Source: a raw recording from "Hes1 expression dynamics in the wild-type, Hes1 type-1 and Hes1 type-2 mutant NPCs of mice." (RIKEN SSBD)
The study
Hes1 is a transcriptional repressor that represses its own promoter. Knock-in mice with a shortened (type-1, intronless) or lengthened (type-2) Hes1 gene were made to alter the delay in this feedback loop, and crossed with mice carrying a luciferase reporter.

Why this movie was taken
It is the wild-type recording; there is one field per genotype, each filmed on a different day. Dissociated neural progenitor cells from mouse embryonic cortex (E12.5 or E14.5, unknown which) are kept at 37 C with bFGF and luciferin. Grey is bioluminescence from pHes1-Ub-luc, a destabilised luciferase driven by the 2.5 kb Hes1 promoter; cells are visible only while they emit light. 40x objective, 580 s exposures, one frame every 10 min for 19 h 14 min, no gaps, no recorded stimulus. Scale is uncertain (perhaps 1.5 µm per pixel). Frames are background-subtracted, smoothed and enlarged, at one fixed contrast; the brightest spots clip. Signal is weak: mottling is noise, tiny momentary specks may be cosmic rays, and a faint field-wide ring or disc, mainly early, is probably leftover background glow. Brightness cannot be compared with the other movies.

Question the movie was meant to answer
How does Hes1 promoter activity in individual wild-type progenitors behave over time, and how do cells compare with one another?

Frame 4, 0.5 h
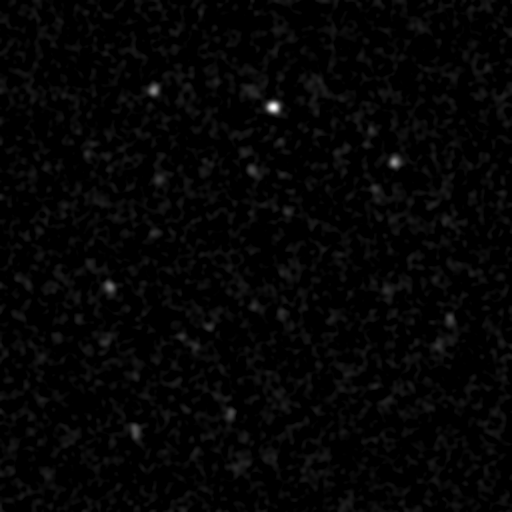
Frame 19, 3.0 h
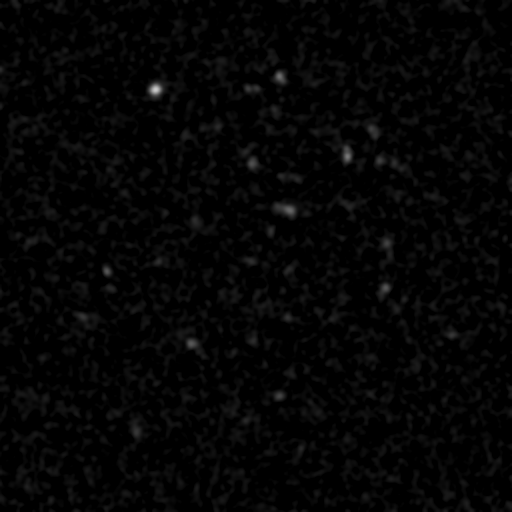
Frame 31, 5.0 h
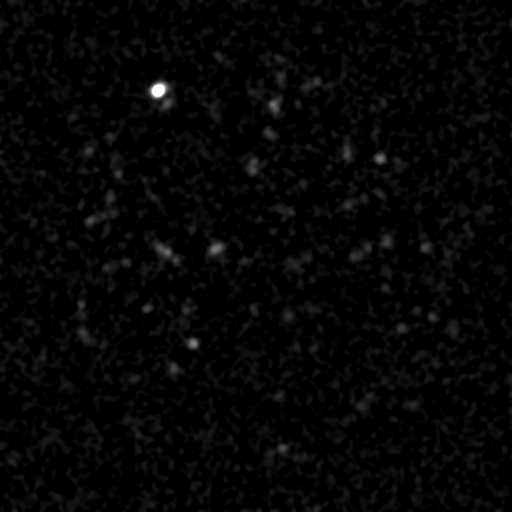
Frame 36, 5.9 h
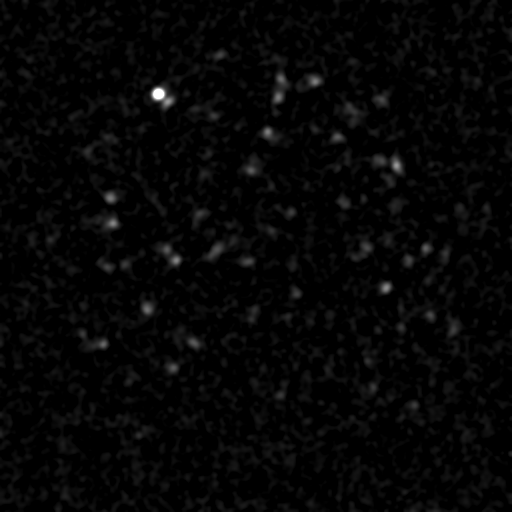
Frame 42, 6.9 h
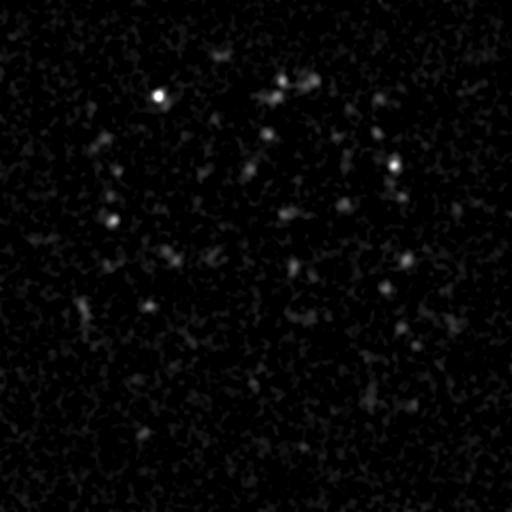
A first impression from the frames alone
Two nearby sites seem to take turns as the active one across the whole recording. Seen: the right-hand site glows at about 0.5-2 h while the leader's site is dark or weak. The leader's site then peaks near 4 h. The right-hand site is bright at about 6-8 h while the leader's site is near noise. The leader's site is high from about 8.5 to 16 h. After that collapse the right-hand site becomes the brightest emitter and leads until 19.2 h. The earlier notes did not link the final leader to the 0.5 h and 6-8 h emitters at the same place. Known: Hes1 represses Dll1, so coupled cells can adopt opposite phases. Inference: this could be a slow, long-lived anti-phase pair, with switches several hours apart, slower than the Hes1 rhythm of about 2-3 h. Weak points: the sites are several spot widths apart, so contact would need processes. Other cells crowd the right-hand site, both sites glow together at about 13-16 h, and the pair was picked after the fact.

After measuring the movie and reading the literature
Two nearby glowing spots alternate, probably by chance
One pair of spots of Hes1 reporter light in a dish of mouse brain progenitors swaps the lead four times in 19 hours, but 13 other pairs in the same dish, many of them far apart, look at least as opposed, so coupling between the two is not shown.

The tests that would establish coupling (Notch inhibition, visible contact, a nuclear marker, replicate wild-type fields) cannot be run here. What can be tested is whether this pair stands out from the others, and after allowing for selection it does not.

What is seen is real: one pair of sites exchanges the lead four times in 19 hours. The right site shines at 0-2 h, the left peaks near 4 h, the right at 6-8 h, the left from 8.5 to 16 h, then the right to the end. Bright phases stand above the 99th percentile of random apertures. The correlation is -0.54 overall but +0.33 at 12.5-15.7 h, when both brighten. The movie's background subtraction does not create opposition at this distance: empty patches near bright sites average r -0.005. Other emitters 10-20 pixels from the right site are resolved from it, but it sinks near noise for three hours, so that one cell persists there is inferred.

The proposed meaning is taking turns through Delta-Notch signalling. Each site emits in only a few long episodes, so opposed traces are common: 14 of 780 pairs are at least this negative, and distant pairs reach -0.67. Three of 780 pairs combine opposition with four lead changes; all include the right site, and two of its partners lie about 250 pixels away. Near and far pairs have equal mean correlation (0.080 and 0.079). One near pair in 50 meets both criteria; chance gives at least one in 29% of time shifts and 17-26% of position shuffles. As the left collapses, the right stays flat.

Several results point the other way. Considered alone, the pair is unusual (p=0.03). Opposed near pairs are slightly frequent (5 of 50 against 42 of 652), though not beyond shuffling (p=0.22). In the type-1 mutant, 4 of 49 near pairs change lead four times, against 1.2 expected (p=0.025 at 40 sites, weaker at 20 and 60, uncorrected). The population test finds 6 planted coupled pairs in 80% of runs but 3 in only 33%. So widespread coupling in this wild-type field is unlikely, while a single coupled pair is not excluded.

The nearest paper opened, PMC7910593, shows contacting muscle stem cells with Dll1 out of phase every 2-3 h. PMC8144840 shows 6-8 h switching of HES5 clusters in tissue. Slow alternation between non-touching Hes1 emitters would be new, but is not established. The source paper was not available.

Conclusion: coincidence among independent slow bursts, about 80%; real coupling about 6-7%.

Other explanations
1. Real slow anti-phase coupling of these two cells by Notch/Dll1, perhaps through processes. About 7%. For: pair-wise p=0.03, mutual opposition. Against: no neighbour excess that survives the nulls, R as alternating with two sites about 250 px away, joint rise at 12.5-15.7 h, no reciprocal step in R when L collapses, no visible contact, and the two sites nearest L correlate positively with it (+0.51 at 36 px, +0.38 at 37 px). Contact and Notch dependence are untested.

2. Different cells occupying one or both sites over time. About 11% as the main cause. For: R near noise for three hours, other emitters within 10-20 px, two lobes at L, no nuclear marker. Against: R's peak stays within a few pixels with a faint residual trace, and L is continuously bright from 8.5 to 16 h. It can also accompany chance.

3. Imaging or processing artefact. About 2%. Focus, drift or luciferin decline would move both sites together (inference). Empty patches beside bright sites show no induced opposition.

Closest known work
Nearest opened: PMC7910593 (passages read). In two-cell colonies of muscle stem cells, Dll1-luciferase oscillates out of phase by about half a 2-3 h period. Same: two emitters in opposite phase by bioluminescence. Differs: Dll1, muscle, contacting cells, fast period, several colonies. What would be new here is slow alternation of Hes1 promoter activity between non-touching cells, and that is not established.

PMC8144840 (passages read): HES5 microclusters in spinal cord slices switch between high and low with 6-8 h persistence; Notch is needed for switching. Same: hours-long switching of a Hes gene. Differs: HES5 protein, intact tissue, neighbours positively correlated.

PMC9399705 (passages read): model of that switching with signalling beyond direct neighbours; states that earlier anti-phase work concerns ultradian oscillations. Differs: theory, HES5.

PMC5393066 (passages read): coupling delay can give in-phase or anti-phase states; cites Shimojo 2016 for anti-phase oscillations in neural stem cells. Differs: engineered sender-receiver cells, fast oscillations.

PMC4701973 (Shimojo 2016): not in the open collection, known here only through that citation.

PMC11789279 (abstract only, not opened): protrusions make distant contacts among spinal cord progenitors.

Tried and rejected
- Pair-wise circular-shift and phase-randomised nulls favour the finding but ignore post hoc selection, so they did not decide it.
- Derivative correlation to remove slow trends: L-R is -0.36; 4.4% of all pairs and 5 of 50 near pairs are as low. Near and far means are -0.05 and +0.02, pair SD 0.23.
- Lag scan: most negative at zero among hourly lags, +0.56 at 4 h. This would fit a cycle of about 8 h, but only about two cycles exist.
- R as only a mixture of its neighbours: those peaks are resolved and differ in time.
- My first draft said neither mutant shows any neighbour excess; the type-1 lead-change count made me narrow that.

